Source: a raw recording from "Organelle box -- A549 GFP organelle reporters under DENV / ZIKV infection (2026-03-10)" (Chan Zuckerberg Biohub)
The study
Live A549 human lung adenocarcinoma cells, each well carrying one GFP-tagged organelle marker (NPM1, H2BC21, ACTB, SLC3A2 or G3BP1), were imaged in 3D every 6 h on a spinning-disk confocal, in dengue-infected, Zika-infected and two uninfected wells. The collection allows organelles and cell shape to be compared across these conditions.

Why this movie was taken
It is one of 16 dengue-well fields (well C4) with this marker, not chosen for what it shows. Left: GFP-tagged SLC3A2, a plasma membrane marker, as a maximum projection that may not span the whole cell depth (gamma 0.7; brightest parts can saturate). Right: label-free phase, one plane, reconstructed from brightfield. Scale 0.353 µm per pixel, each panel about 210 µm wide. Four frames, at 0, 6, 12 and 18 h after the first; filming began a few hours after virus was added, exact delay and dose not given. No channel reports which cells are infected. Cells can move, divide or detach unseen between frames. There is no correction for bleaching, drift or focus. Fields of one well may overlap and are not independent replicates.

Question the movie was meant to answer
Do the SLC3A2 signal, cell shape, cell number or phase texture change over 18 h in a dengue-exposed well, and does any change differ from Zika and uninfected wells?

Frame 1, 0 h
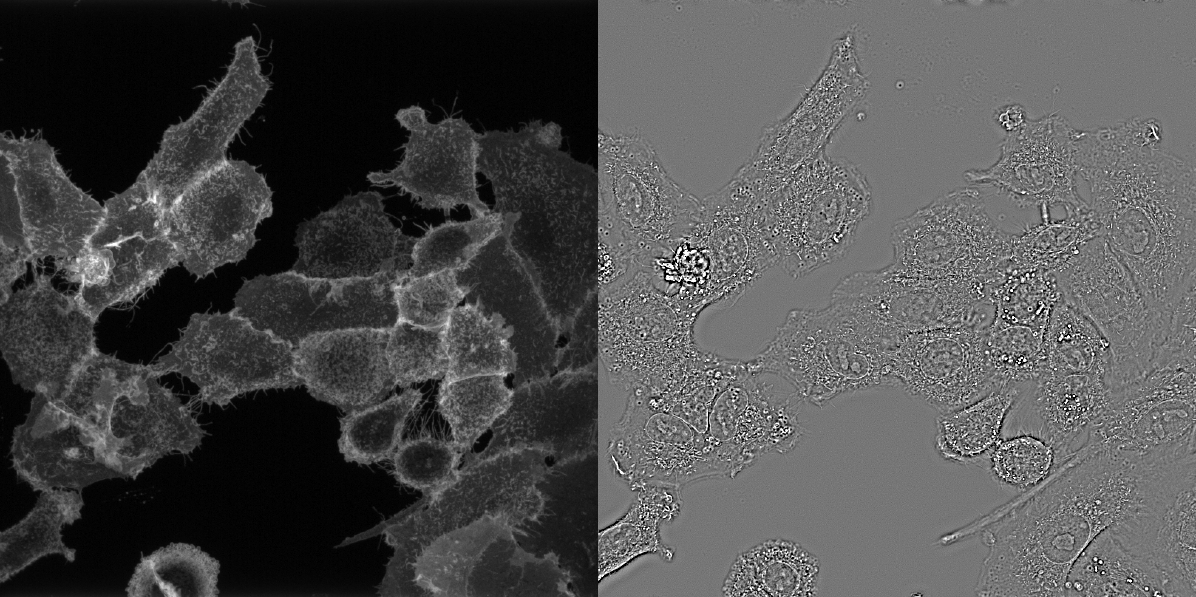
A549 cells, an epithelial lung cancer line, sit here in loose islands with bare substrate between them. Their tagged protein, SLC3A2 (CD98 heavy chain), is known to carry amino-acid transporters such as LAT1 to the cell surface and to bind β1 integrins, so it serves both feeding and adhesion. Dengue virus enters by endocytosis and replicates on ER membranes; any change at the plasma membrane would therefore probably be indirect, through altered protein synthesis, trafficking, adhesion or cell death.

SLC3A2 now lines the whole surface. It outlines short microvillus-like ridges and fine filopodia or retraction fibres at free edges, and is strongest at cell contacts, where two membranes meet and stand edge-on. Dark centres in taller cells may mean that the projection misses their tops, rather than that the protein is absent. Large, flat cells on one side of the field are dimmer than their compact neighbours, so signal differs between cells from the outset.

Most cells are spread, with visible nuclei and granular cytoplasm. Two compact cells, one round and one pear-shaped, sit side by side below the central island, with retraction fibres stretching from them to it. They have drawn in while staying tethered, perhaps around a division, but no chromosomes can be made out in either. A coarse, highly refractile clump on one island is probably a dying cell or its remains. Neither identifies infection: this is a few hours after virus addition, and uninfected cultures contain such cells too.

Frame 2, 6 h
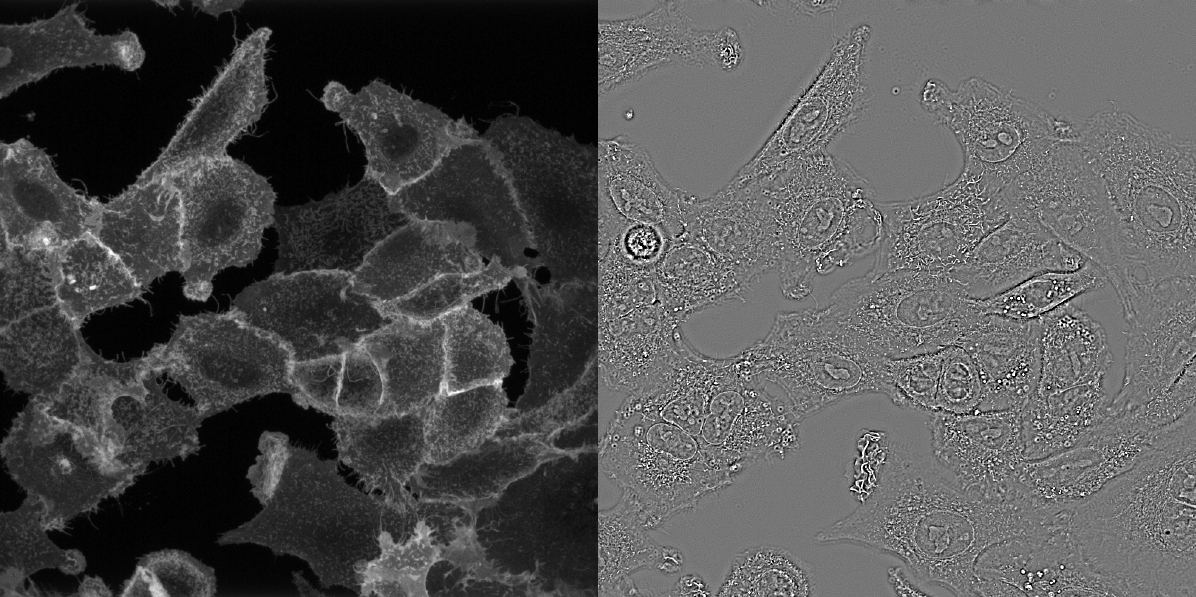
The cells keep migrating, spreading and tightening contacts, with no sign so far of SLC3A2 being lost from the surface. In the central island, two small cells, each with its own nucleus, now share a straight, strongly labelled border where one larger cell lay before. They are probably new daughters, though rearrangement in the unseen 6 h could also produce this. A neighbouring border was already present and now looks brighter; taller, more upright membranes would do this without any added protein.

The two compact cells have been replaced by two spread cells with clear nuclei, so they have probably re-spread rather than detached. A flat cell now occupies formerly bare substrate below the island, and a cell above it has moved with its refractile knob. Such knobs of crumpled, SLC3A2-rich membrane also sit on the tips of uninfected cells, so a knob is not by itself a sign of death. The coarse refractile clump is gone, while a dark-rimmed round body about 13 µm across lies nearby, perhaps its remains or another rounded or dying cell. Cells now cover roughly 68% of the field, up from 56%, partly by entering from its edges. Nothing here separates infection from ordinary A549 behaviour.

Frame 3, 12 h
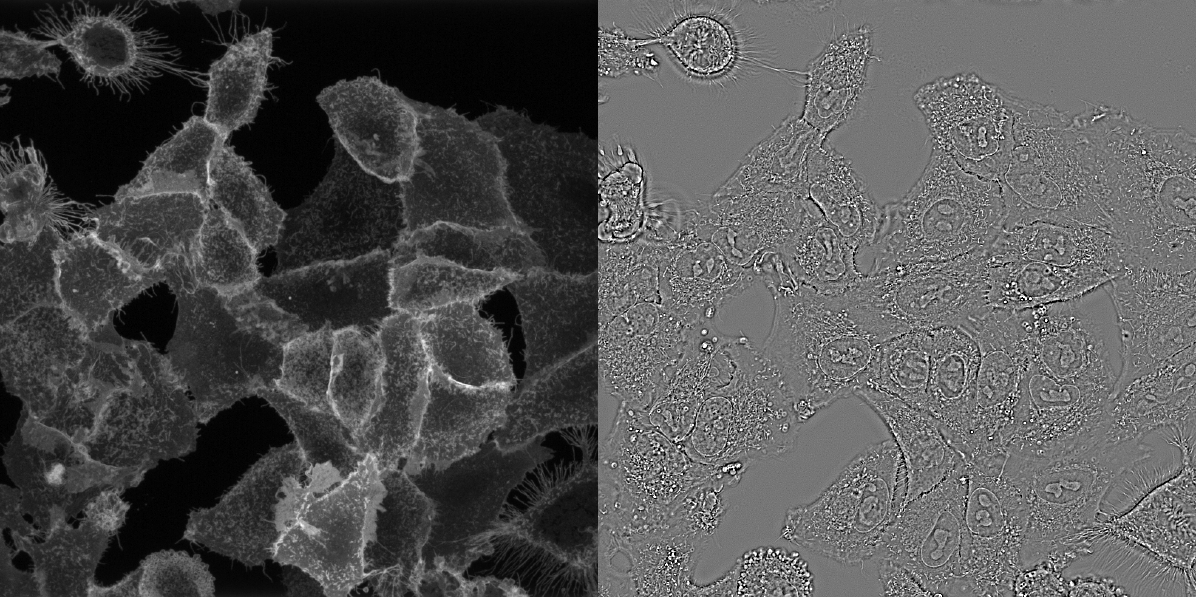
Several A549 cells are now dividing or have recently divided, while the rest spread and close gaps. A rounded cell at the upper left bristles with retraction fibres; phase shows no nuclear envelope inside it but a central array of short, dense rods, so it is almost certainly in mitosis with condensed chromosomes. A contracted, fibre-tethered cell at the lower-right edge has a similar array and no visible nucleus, so it is probably mitotic too. In other cells, mitotic entry is known to dismantle focal adhesions, which permits rounding and leaves retraction fibres behind (PMC9106588). SLC3A2 remains on their surfaces and on the fibres. A third contracted cell at the left edge is lobed and blebbing; it could be dividing, detaching or dying.

The paired cells in the central island still share a border and each keeps one nucleus. They now stand out with dense microvillus-like texture, consistent with new daughters settling in. Several smaller cells occupy the upper-left island where fewer, larger ones lay, so division is likely there too, though migration could contribute.

The cell beside the pair has spread into the adjoining gap while its nucleus barely moved, and its SLC3A2 has become smoother and roughly a fifth dimmer around the nucleus. Flattening probably unfolds its membrane, leaving less per projected area; lower protein cannot be excluded. Below, a strongly labelled cell extends smooth lamellae over or under dimmer neighbours.

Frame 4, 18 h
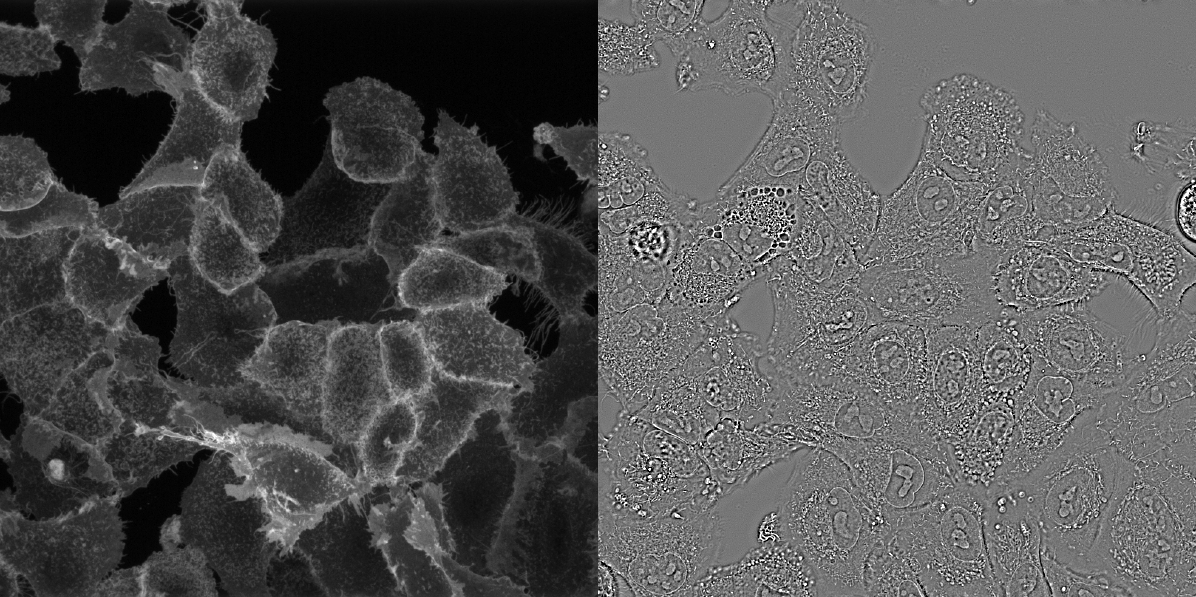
The A549 cells keep multiplying and spreading through the islands, and SLC3A2 stays on their surfaces. Beside the earlier pair, two small cells with strongly labelled edges, each with a nucleus, now occupy ground where one larger cell lay: probably another division, though unseen rearrangement could contribute. Spread cells with clear nuclei have replaced the mitotic cells at the upper left and lower right, which fits mitotic exit and re-spreading, provided these are the same cells or their daughters. Near the right edge another cell, fringed with retraction fibres, holds a rosette of separate dense rods and no nuclear envelope, so a new mitosis is under way. Cells now cover about 77% of the field.

The bright lamellar cell has apparently moved up and stretched, fanning smooth lamellae across neighbours while a fibre bundle still tethers one end.

The clearest possible stress response is new: in the upper-left island, one cell's cytoplasm is packed with round bodies about 1 to 4 µm across, and an adjoining cell carries finer ones. Both nuclei were there 6 h earlier without them. Their dark centres and bright rims in phase suggest fluid-filled vacuoles rather than dense lipid, and no SLC3A2 rings surround them, so they are probably not simply pinched-in surface membrane. Swollen ER or endosomes would fit. A sister dengue field also gains such foamy cells by this time, while one field from each uninfected well does not, so infection is a plausible cause but unproven.

A refractile body lies where one sat at 6 h, and a rounded cell at the right edge could be dying or mitotic. There is no widespread cell loss.

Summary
A549 cells use their surface membrane for feeding, contact and grip, and SLC3A2 is known to support this by carrying amino-acid transporters and binding β1 integrins. Throughout the movie it lines the cell surface, marking microvillus-like ridges, filopodia and cell contacts.

At 0 h the cells form loose islands. By 6 h they have spread and tightened contacts, and two small cells sharing a straight border lie where one larger cell was, probably after division. At 12 h this pair persists with dense surface texture, and a neighbour has flattened and dimmed, probably because its membrane unfolded. One rounded cell on retraction fibres shows condensed chromosomes and a contracted one probably does too, so these withdrawals belong to mitosis. By 18 h spread cells occupy both sites, a second probable daughter pair has appeared and another cell is in mitosis. Two adjoining cells have filled with vacuole-like bodies within the last 6 h. A few refractile or rounded bodies may be dying cells, but most cells stay attached, and the islands cover more substrate.

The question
This movie answers it only partly. SLC3A2 shows no general loss from the surface: its mean signal per covered area is flat over 18 h (within about 3%), while single cells and contacts rise or fall with height, folding and contact. Cell shape changes continually, with mitotic rounding at 12 and 18 h. Cell number rises, from roughly 30 to 45 nuclei or cells by eye, and cover from 56 to 77%; both division and migration contribute. Phase texture changes most clearly in the vacuolated cells at 18 h, without a clear field-wide shift.

This field alone cannot say whether any change differs from Zika or uninfected wells. In a small comparison, mean SLC3A2 signal per covered area rose about 11 to 13% in one field from each uninfected well, fell about 16% in a second dengue field, and rose 5% or fell 18% in two Zika fields. Signal was already lower in all the virus fields at 0 h, so well, density or expression differences could explain this. Foamy cells appeared by 18 h in both dengue fields and neither uninfected one, and some Zika cells had large vacuoles beside the nucleus. These are hints, not a test: each virus has one well, fields are not replicates, and infected cells are unmarked.

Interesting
1. Two upper-left cells fill with vacuole-like bodies between 12 and 18 h, without SLC3A2 rings. Zika infection is known to vacuolate other human cells, with dilated ER proposed as the source (PMC7508361); dengue activates ER stress pathways in A549 cells (PMC2045667). Their presence is clear, their identity and link to dengue are not. ER, lysosome and lipid dyes, plus staining for viral envelope or double-stranded RNA, compared across all wells, would test this.

2. One strongly labelled cell spreads smooth lamellae across dimmer neighbours at 12 and 18 h, perhaps crawling over or under them. The overlap is fairly clear; its layering is not. Z-stacks and filming every few minutes, with an actin marker, would show which cell lies on top and whether the sheets are active protrusions.

3. Flat cells carry dimmer SLC3A2 than compact ones, and a flattening cell dims by about a fifth by 12 h. Membrane folding could explain this, as could different protein levels or missed depth. I am moderately confident of the link with shape, less of its cause. Summing full-depth signal per cell, with a second membrane dye, would separate these.

